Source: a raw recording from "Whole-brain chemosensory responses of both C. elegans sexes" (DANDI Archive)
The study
Adult C. elegans hermaphrodites and males (NeuroPAL strain with GCaMP6s in all neuronal nuclei) are held in a microfluidic chip while food, pheromone, odour, salt, osmotic and toxic cues flow past the nose in random order, 15 s each followed by 45 s of buffer, to compare chemosensory activity across the brain between the sexes.

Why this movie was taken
It is one recording of many, not chosen for what it shows, and may be uneventful. One adult hermaphrodite (20220427_h3) is folded in a U-shaped trap. Left panel: whole field, head on the left with nose up, tail on the right, mid-body out of view; green is GCaMP6s (brighter means more calcium), magenta a calcium-insensitive red marker of neuronal nuclei. Small specks along the body can be gut autofluorescence. Right panel: the same head enlarged 2x, GCaMP6s alone in gray. 100 mM NaCl (low salt) is delivered from 15.0 to 30.1 s, its first presentation in the recording, with buffer before and after. The clip has 160 frames over 59.77 s, about 0.38 s apart; pixels are 0.4 µm in the left panel. Each frame is a maximum projection of 23 planes, so depth is lost and nuclei can overlap. Contrast is fixed; motion and bleaching are uncorrected; the picture may be rotated or mirrored.

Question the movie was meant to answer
Does calcium in head or tail neuronal nuclei change around the low-salt stimulus, and if so, when and where?

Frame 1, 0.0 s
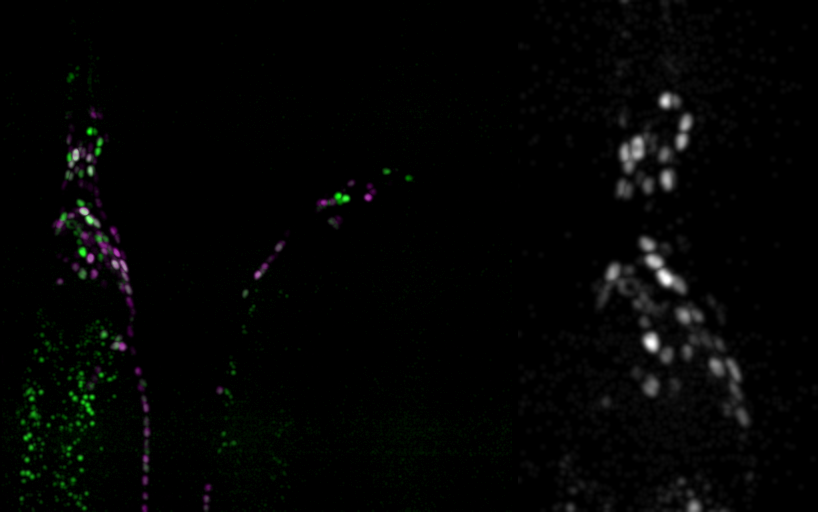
The nervous system of this adult hermaphrodite, 302 neurons in all, is seen here through its head and tail nuclei. In the head, an anterior group of nuclei is separated by a nucleus-poor gap, probably where the nerve ring's neurites run, from the larger lateral and ventral ganglia behind it. Those taper into the ventral cord, whose motor neuron nuclei form a single file along the body. The tail ganglia lie at the other end, and the speckling in the mid-body is mostly gut granules.

Amphid sensory neurons in the lateral ganglia send dendrites to the nose and axons into the ring, where interneurons turn their signals into movement commands. In other work the ASE pair is the main salt sensor, ASEL responding to increases and ASER to decreases; tail phasmid neurons also sense chemicals. The coming NaCl pulse tests which cells respond to its onset or removal.

For now the worm is in buffer. GCaMP6s is already uneven: a few lateral-ganglion nuclei, several anterior ones and an adjacent tail pair are bright, while many neighbours show mainly the red marker. This could reflect ongoing spontaneous activity or unequal sensor expression; one frame cannot separate them, so it serves as the baseline. Position alone does not identify individual neurons.

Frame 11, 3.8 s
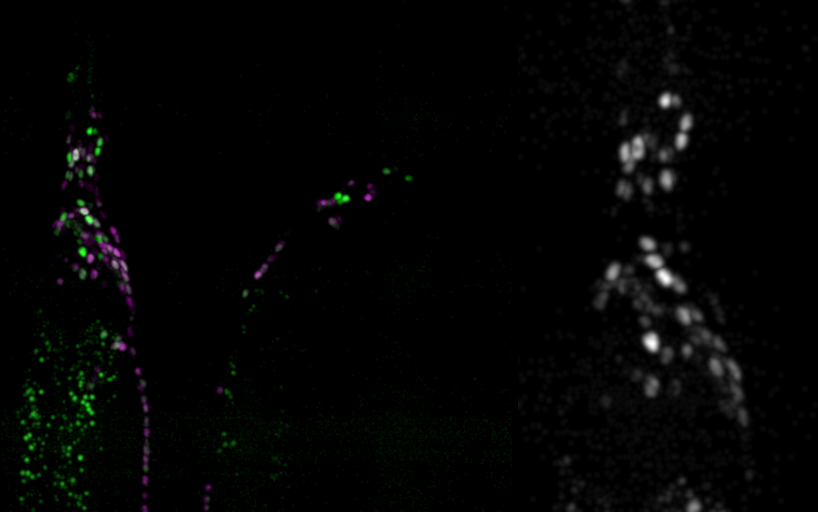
Part of the worm's nervous system is already changing in plain buffer, while its brightest cells hold still. The middle nucleus of the short row of three bright lateral-ganglion nuclei loses about 15% of its GCaMP6s signal by 3.8 s. A ventral-ganglion nucleus near the start of the cord file loses about 20%, and a cord nucleus behind it about 30%. Over the same seconds one dim ventral nucleus and a dim nucleus in the tail gain signal. The posterior neighbour in the row, most of the anterior group and the bright tail pair stay nearly constant.

A shared, smooth fall in scattered cells looks more like neurons leaving an active state together than like separate bursts. The red marker, meant to ignore calcium, fades in the same nuclei, however, so a change in depth could contribute although the head slides by well under a micrometre. The pre-salt baseline is therefore not flat.

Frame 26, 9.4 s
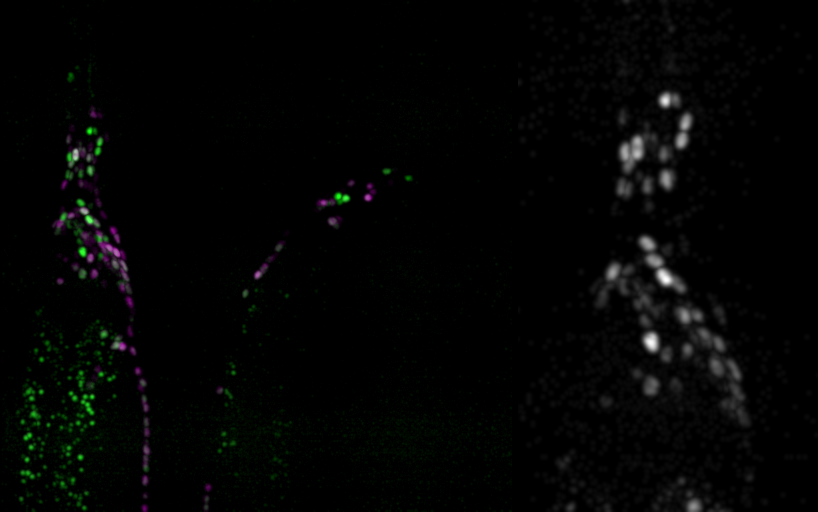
The worm's drifting set of neurons keeps falling in buffer, so the nervous system is not simply at rest. By 9.4 s the middle cell of the lateral row has lost over a quarter of its starting GCaMP6s signal and the ventral-ganglion nucleus near the cord about 30%. Nuclei of the ventral cord, both behind the head and near the tail, fade with them. One dim ventral nucleus has instead risen by more than half, and a dim tail nucleus has also brightened. The posterior neighbour in the row and the bright tail pair hold steady, where tonic calcium or high sensor expression remain the options.

In other work, trapped worms show slow, opposed swings among interneurons of the backward and forward motor programs (PMC13661047). The opposite trends here, spread from head to tail, resemble such a swing. That reading stays tentative, because the red marker follows the same trends in the same nuclei, which pure calcium changes should not cause.

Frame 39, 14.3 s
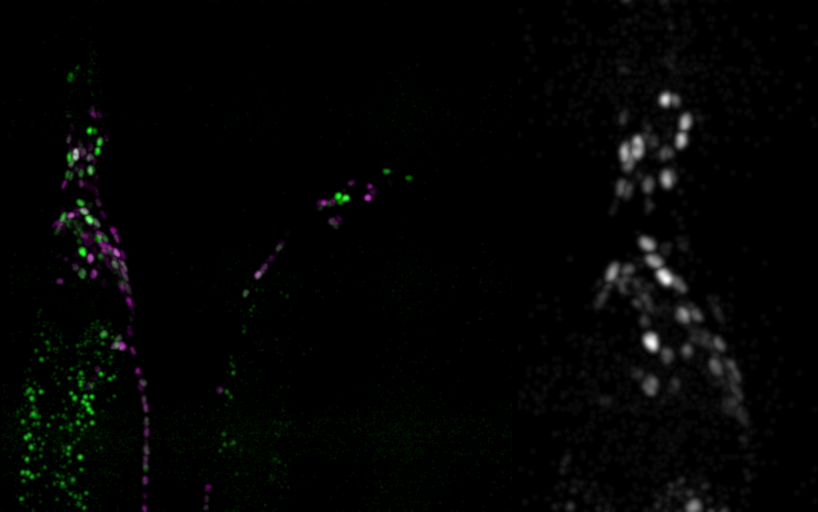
The worm's falling set of neurons reaches its lowest level just before salt is due. The middle cell of the lateral row loses a little more GCaMP6s signal and by 14.3 s has dropped by about a third since the start, to slightly below its anterior neighbour. The ventral-ganglion nucleus near the cord and the cord nuclei behind it also flatten out near their minimum. The decline has slowed steadily, as expected when calcium clears after an earlier period of activity.

Other cells follow different courses. A dim tail nucleus that had brightened now dims by about a third, and a small nucleus beside the outer lateral group gains about 40%, so bleaching cannot explain everything. The red marker again moves with these changes, which leaves depth or focus shifts as an alternative. The bright tail pair and most of the anterior group stay constant. Because all this precedes the stimulus, later changes in the same cells need more than good timing to count as salt responses.

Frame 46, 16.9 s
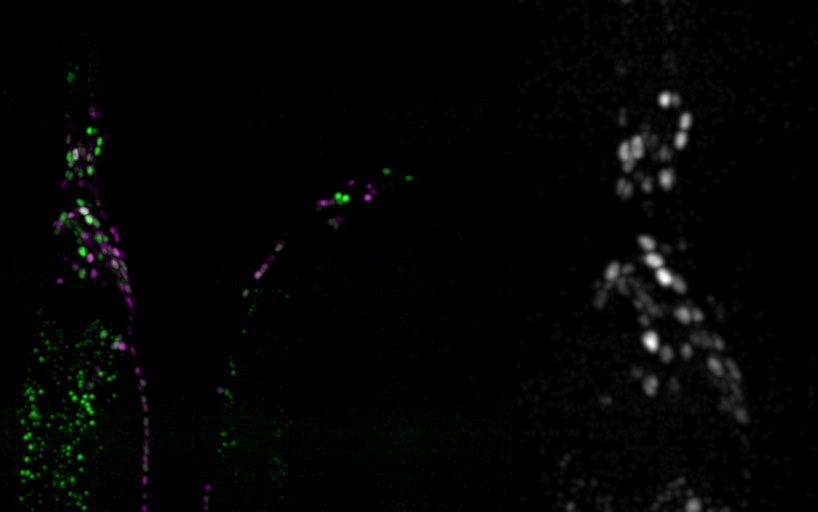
The first salt-timed change begins in a neuron just behind the nerve-ring gap. The middle cell of the bright lateral-ganglion row leaves its low level at about 15.8 s, and by 16.9 s its GCaMP6s signal has risen by more than half, to roughly three quarters of its posterior neighbour. That neighbour changes by less than 10% and the anterior one does not brighten. The rise follows the nominal switch by under a second, a delay that would fit flow to the nose followed by transduction.

The red marker in the same nucleus also more than doubles, although the head moves by only about a tenth of a micrometre. Calcium is still the likely driver, since the touching nuclei do not jump, but a depth change is not excluded. ASEL gives calcium transients to salt increases in other work (PMC8429449); an interneuron driven by salt, or one whose fall simply reversed, would fit as well. A cord nucleus behind the head starts to rise too, two anterior nuclei dip by about 15%, and the tail pair holds steady.

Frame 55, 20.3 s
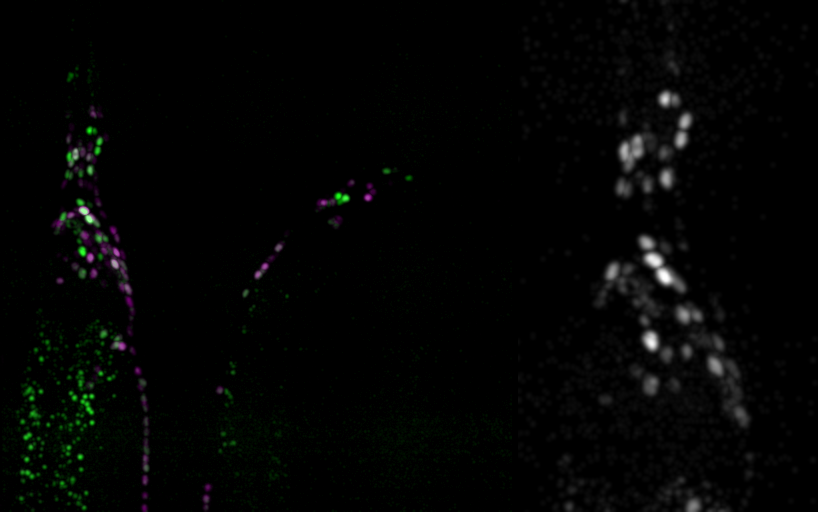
The change spreads from one head cell to a wider set of neurons while NaCl flows. The middle cell of the lateral row nearly matches its posterior neighbour by 18.8 s and then levels off at about twice its pre-salt GCaMP6s signal. The ventral-ganglion nucleus near the cord starts at about 17 s and has gained some 80% by 20.3 s. Cord nuclei behind the head and near the tail rise as well, the latter mostly after 18 s, while the dim tail nucleus that had been high in buffer falls by over a third between 16.9 s and its level just before salt to now.

These cells had also declined together before the stimulus. A sensory signal that tips the motor circuit into another state would explain an early head cell followed by cord cells, and in other work AVA command neurons are wired to the A-type motor neurons that drive backward movement (PMC5780044). A spontaneous switch would look similar. The red marker rises in the same nuclei, so calcium is probable but not isolated. Most anterior cells and the bright tail pair remain steady.

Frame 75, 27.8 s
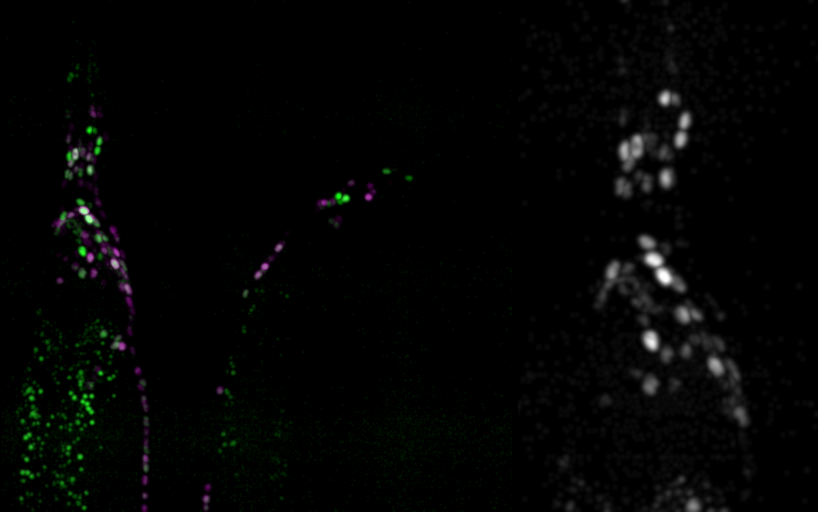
The worm's co-varying neurons settle into a high state for the rest of the salt pulse. The middle cell of the lateral row keeps its GCaMP6s signal flat from 20.3 to 27.8 s, which favours continuing calcium entry over one brief burst. The ventral-ganglion nucleus near the cord climbs by another quarter and levels off at about 24 s, more than twice its pre-salt level. Cord nuclei behind the head and near the tail plateau at about the same time, and the dim tail nucleus that opposes them stays low.

ASEL produces transients to salt increases in other work (PMC8429449), so a level plateau shared with cord cells points as readily to an interneuron in a motor state as to a salt sensor. The red marker also stays high in these nuclei, so depth remains an alternative. Signal just behind the most distinct outer lateral nucleus grows by about a third. Most anterior cells and the bright tail pair stay steady, so the change is distributed but not brain-wide.

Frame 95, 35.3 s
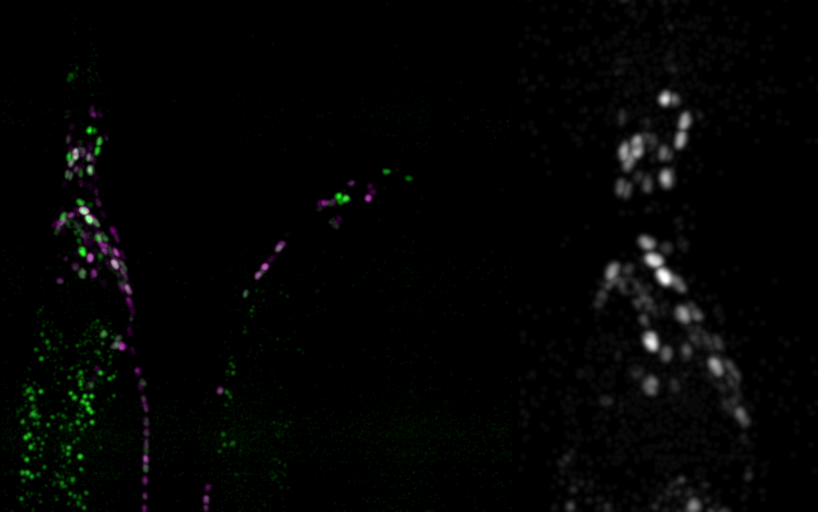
The worm's active set of neurons mostly outlasts the withdrawal of NaCl. The middle cell of the lateral row keeps its GCaMP6s signal through the switch to buffer at about 30 s and then falls by only 7% by 35.3 s. The ventral-ganglion nucleus near the cord loses about 5%, and the cord nuclei near the tail remain at their plateau. The small early step in the lateral cell could be lost salt drive, with washout and slow sensor decay stretching it, but a cell tied tightly to salt should have fallen further in 5 s.

Persistence shared by head and cord cells suits a self-sustaining motor state that the stimulus may have started but does not hold. No neuron shows an equally sharp rise at salt removal, so an ASER-like OFF response is not evident. One dim anterior nucleus gains about 20%, but its red marker brightens too. The bright tail pair stays steady.

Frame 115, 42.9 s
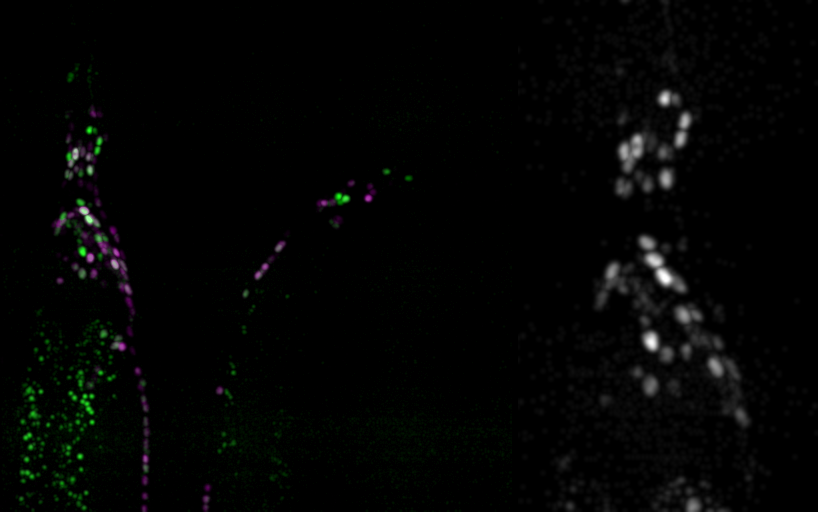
The worm's active neurons decline slowly together in buffer. The middle cell of the lateral row loses another 12% of its GCaMP6s signal between 35.3 and 42.9 s and is now clearly weaker than its posterior neighbour. The ventral-ganglion nucleus near the cord falls by a similar fraction, a cord nucleus behind the head by about a fifth, and one cord nucleus near the tail by about half. A common decline from head to tail links these cells to each other more firmly than it links any one of them to salt.

The fall takes many seconds, whereas the lateral cell rose in about two. Slow calcium clearance could contribute, but this cell is still some 75% above its pre-salt level almost 13 s after salt ended, so lingering excitability or a fading motor state is the likelier cause. The red marker fades in the ventral and cord nuclei as well. No delayed OFF response appears, and most of the anterior group and the bright tail pair stay steady.

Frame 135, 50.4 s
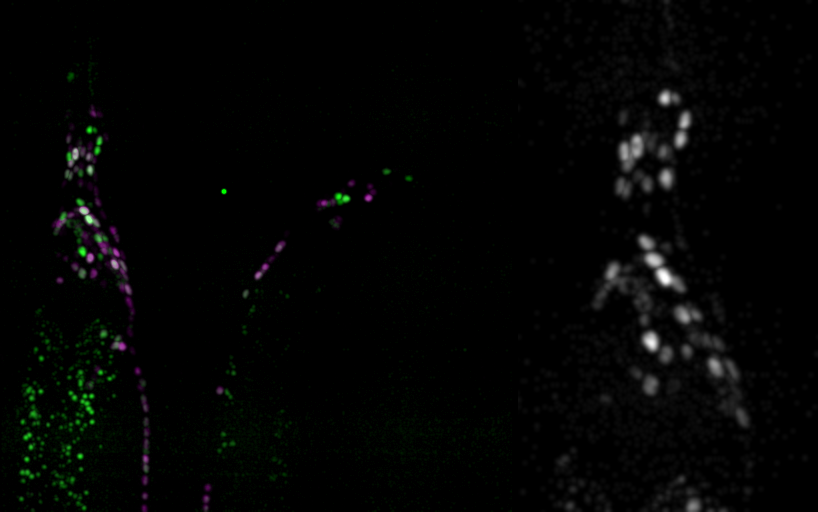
The worm's co-varying neurons pause on an intermediate plateau. The middle cell of the lateral row holds its GCaMP6s signal almost constant from 42.9 to 50.4 s, at about four fifths of its level during salt. It is still well above its pre-salt level, so this is not a return to rest. The ventral-ganglion nucleus near the cord and the cord nucleus behind it are just as flat, and one near the tail changes little.

A level held for over 7 s after a decline is hard to obtain from calcium clearance alone. It suggests that calcium entry continues in these cells some 20 s after salt ended, as in a maintained motor state. In the ventral ganglion, the elongated nuclei beside the brighter one leading into the cord gain about 40% from about 46 s, but their red marker rises with them and the timing is too late for salt. No late OFF response appears, and the bright tail pair stays steady.

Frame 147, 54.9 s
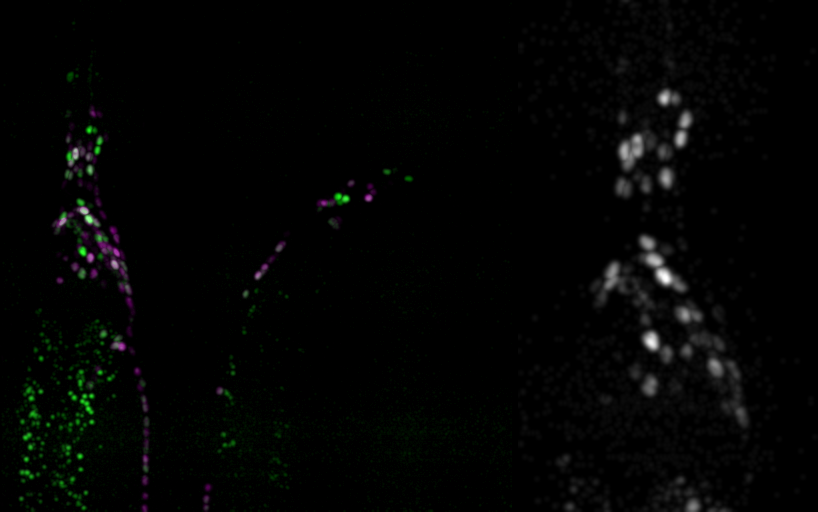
The worm's co-varying neurons leave their plateau together and begin a faster fall. From about 52 s the middle cell of the lateral row loses GCaMP6s signal several times faster than it did after salt withdrawal, and is down by nearly a fifth at 54.9 s. The ventral-ganglion nucleus near the cord loses about 20% in the same interval, and cord nuclei behind the head and near the tail drop with them. An accelerating fall more than 20 s after salt removal is not the tail of sensor decay or washout. It looks like the end of a shared active state, unrelated to any stimulus switch.

In the outer lateral group, signal just behind the most distinct nucleus rises by about 60% from about 53 s. It could be a neuron switching on as the others switch off, but its red marker roughly doubles, so a nucleus entering the imaged depth is as likely. Most of the anterior group and the bright tail pair hold steady.

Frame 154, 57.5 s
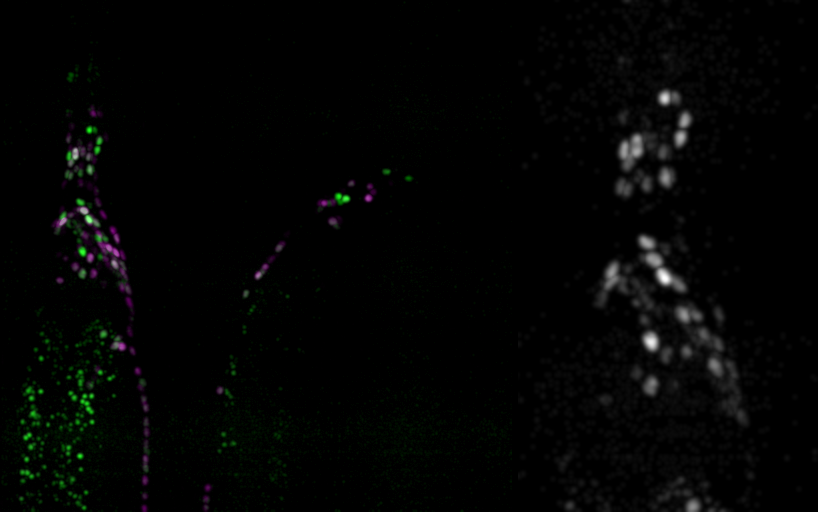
The worm's neurons continue a coordinated switch, with one set falling as another rises. The middle cell of the lateral row loses a further 13% of its GCaMP6s signal by 57.5 s, the ventral-ganglion nucleus near the cord about as much, and the cord nucleus behind it about a quarter. Meanwhile a faint nucleus on the outer edge of the ventral ganglion appears, two nuclei beside it brighten, one by about half, and the dim tail nucleus nearly doubles. These are cells that were also raised in the buffer period around 9 s, when the first set was fading.

Opposite changes that recur with the same members, in head and tail at once, fit two competing groups such as the backward and forward motor circuits, which inhibit each other in other work (PMC5780044). The red marker changes in both sets, so a repeated roll of the body would be another explanation. The signal behind the outer lateral nucleus stays high. Most of the anterior group and the bright tail pair remain steady.

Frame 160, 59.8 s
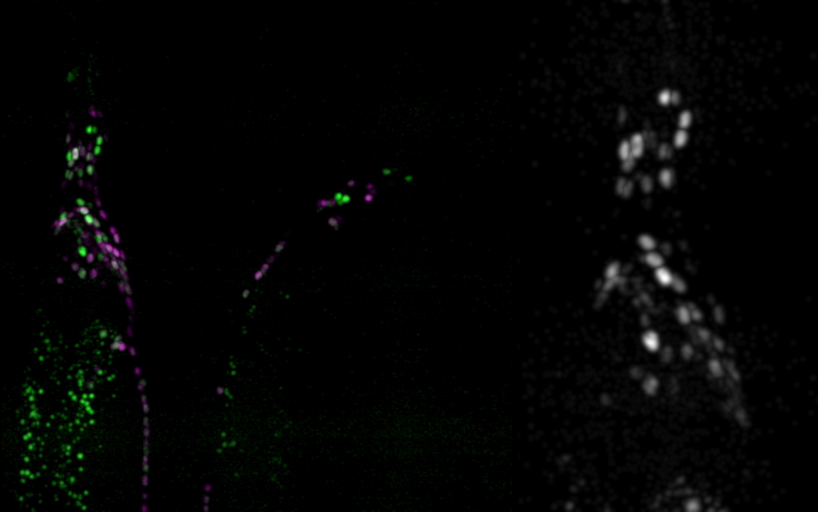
The worm's nervous system ends the clip close to the pattern it had just before salt. The middle cell of the lateral row loses a further tenth or so of its GCaMP6s signal and is now level with its anterior neighbour, within about 10% of its 14.3 s value. The ventral-ganglion nucleus and the cord nucleus behind it are near their pre-salt lows. The opposing cells, including the faint nucleus on the outer edge of the ventral ganglion and the dim tail nucleus, gain or hold.

Over the whole minute, these cells fell in buffer, rose from about a second after salt onset, outlasted the pulse by more than 20 s and fell again with no stimulus change. The lateral cell's fast rise is salt-timed. The rest of its course is shared with ventral and cord neurons, which fits a motor or command neuron at least as well as ASEL. Because the red marker followed the same course, NeuroPAL identity, repeated pulses and depth-resolved traces are needed to establish a calcium response to salt.

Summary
Amphid neurons sample fluid at the nose and signal through nerve-ring interneurons to motor neurons. In buffer (0-15 s) the middle cell of the bright lateral-ganglion row, a ventral-ganglion nucleus near the cord, and cord nuclei behind the head and near the tail lost GCaMP6s signal together, the lateral cell by about a third. From 15.8 s the lateral cell rose, half-way by 16.9 s and doubled by about 20 s. The ventral nucleus followed, half-way by 19.5 s, and more than doubled, with the cord nuclei. All stayed high through salt, declined slowly after 30 s, paused from about 43 to 51 s and fell faster from 52 s to near pre-salt levels. A few ventral nuclei and a dim tail nucleus ran roughly opposite. The bright tail pair and most anterior cells stayed steady.

The red marker followed the same course in the changing nuclei, while the head slid by only about half a micrometre or less all minute. Calcium and depth changes are therefore not separated.

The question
The movie answers partly. GCaMP6s changes around the stimulus in a lateral-ganglion nucleus, a ventral-ganglion nucleus and cord nuclei, and a dim tail nucleus falls. Only the lateral cell's rise is sharply timed to salt onset, and nothing rises sharply at removal. Three things weaken a sensory reading: the same cells fell together before salt, they outlasted it by over 20 s, and they fell again with no stimulus. A male given plain buffer also shows two-fold swings in head and cord nuclei, some under way before its flow switch, and two other hermaphrodites given this salt show no bright head nucleus doubling at onset. A motor-state change, triggered by salt or merely coincident, fits at least as well as ASEL, which gives transients to salt increases (PMC8429449). Repeated pulses, tracked 3D traces and NeuroPAL identities are needed.

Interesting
1. The lateral cell leads the ventral and cord cells by 1-3 s and correlates with them (r about 0.8 to 0.95). It may be a command neuron such as AVA, which is coupled to A-type motor neurons (PMC5780044). In other work AVA-group neurons respond even to buffer-to-buffer switches, though more weakly (PMC13661047). The shared course is clear, the identity a guess. Identifying the cells and comparing salt with buffer pulses would test it.

2. The red marker varies two-fold or more in individual nuclei while touching neighbours stay constant, and similar covariation occurs in the other worms examined. Motion can produce correlated red and green changes (PMC9518861), but changes in single nuclei at both ends of the body are hard to explain that way. The red signal may not be fully independent of activity. Confidence in the covariation is high, in its cause low. A strain with calcium-insensitive GFP and the same red marker would separate these.

3. The bright tail pair has strong GCaMP6s with little red signal and drifts by no more than about 10-15% in a minute. This could be tonic calcium, high sensor expression or autofluorescence. Silencing these cells, or a worm without GCaMP, would help.

